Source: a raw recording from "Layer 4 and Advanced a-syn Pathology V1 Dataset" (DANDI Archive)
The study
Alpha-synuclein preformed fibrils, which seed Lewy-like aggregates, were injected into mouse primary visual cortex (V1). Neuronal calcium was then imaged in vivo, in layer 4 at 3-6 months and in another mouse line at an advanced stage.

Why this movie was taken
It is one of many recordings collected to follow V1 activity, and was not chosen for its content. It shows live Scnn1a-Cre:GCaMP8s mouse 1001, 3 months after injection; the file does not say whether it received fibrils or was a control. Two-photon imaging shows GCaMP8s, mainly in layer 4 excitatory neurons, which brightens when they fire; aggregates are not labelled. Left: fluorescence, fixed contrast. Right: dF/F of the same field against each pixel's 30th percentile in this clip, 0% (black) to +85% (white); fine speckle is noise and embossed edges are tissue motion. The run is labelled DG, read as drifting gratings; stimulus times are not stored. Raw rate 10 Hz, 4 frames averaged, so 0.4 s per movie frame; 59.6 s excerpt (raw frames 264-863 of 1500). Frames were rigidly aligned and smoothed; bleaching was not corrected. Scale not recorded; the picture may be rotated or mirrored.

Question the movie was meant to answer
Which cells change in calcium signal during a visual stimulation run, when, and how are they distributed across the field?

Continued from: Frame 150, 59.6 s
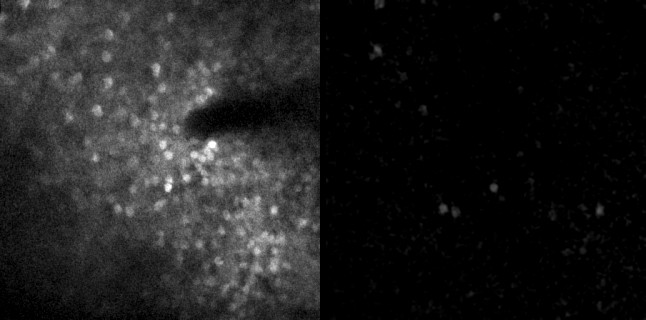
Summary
In this V1 field, mainly layer 4 excitatory neurons receive thalamic and local excitation. Their spikes admit calcium, which GCaMP8s reports in somata, while the haze between them pools activity in labelled dendrites and axons, including blurred light from outside the plane. The network alternated between shared surges and quiet troughs, with sparse neurons firing on their own schedules within both.

Neuropil was highest at the start (about 40% above baseline), fell by half by 2.4 s, rebounded near 3.2 s and was quiet by 4.8 s. Only weak lifts followed until activity built from 23.2 s, with surges near 25 s (again about 40% below the vessel) and 27 s. Low activity from 28.4 s, broken by a lift at 31.6-32.0 s, gave way to a surge at 35.2-37.6 s, then the deepest trough at 39.6-40.8 s. Further surges came at 48.0-49.6, 50.8-52.4 and 56.8-57.6 s. Selected somata, including the cluster beside the vessel, often outlasted them.

Surges raised the vessel strip and weakly labelled tissue by nearly the same fraction as the band, so the haze is not purely local. Changes in which part of the band was brightest, as at 24.4-25.2 s, argue against a uniform illumination change. The final trough was no lower than earlier ones, and bleaching was slight.

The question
The movie answers this partly. Roughly 100 scattered somata throughout the diagonal labelled band showed clear rises lasting at least two frames, mostly singly or in pairs and small groups, with no clear map of activity. About 15 to 25 were active together in the first seconds and near 25.6 and 52 s, but often fewer than 8 in the troughs. Several fired repeatedly: one below and left of the vessel tip from 44.4 s and again from 56.4 s, and one well below the vessel near 17-23 s and again from 55.6 s. When cells brightened is clear to about 0.4 s, except where blur or display saturation hides it. Why they fired is not: without stimulus times, grating responses, tuning and spontaneous firing cannot be separated, and fibril effects cannot be judged.

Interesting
First, the surges showed no regular rhythm that would point to gratings, and a spontaneous run from the same mouse two months later had surges just as large. Somata clearly blurred only near 25 and 27 s, and slightly at 3.2 s; the surges at 35.2, 48.0, 51.2 and 57.2 s came with sharp cells. Arousal or internally generated activity may therefore drive many surges, with movement involved in some. Confidence is moderate that surges do not need gratings, low for the cause. Running, pupil and stimulus records, plus an activity-independent label to correct depth motion (as in PMC7318612), would test this.

Second, some neurons fired largely apart from the network. The one below and left of the vessel tip was high from 44.4 s through low activity, dimmed after 48.4 s as others took over, and came on again just before the 57 s surge. GCaMP8s halves within about 0.7 s in V1 (PMC10060165), so such long signals mean continued spiking. This could be selective tuning or weak coupling to the population. Confidence is moderate for the decoupling. Repeated gratings and grey-screen recordings, with neuropil subtraction, would test it.

Third, the bright vessel-side cluster could have high indicator expression or raised resting calcium, yet its cells still responded (35.2 and 51.2 s). Confidence is low about the cause. A calcium-independent reference or lifetime imaging, followed by histology for aggregates, could separate these.

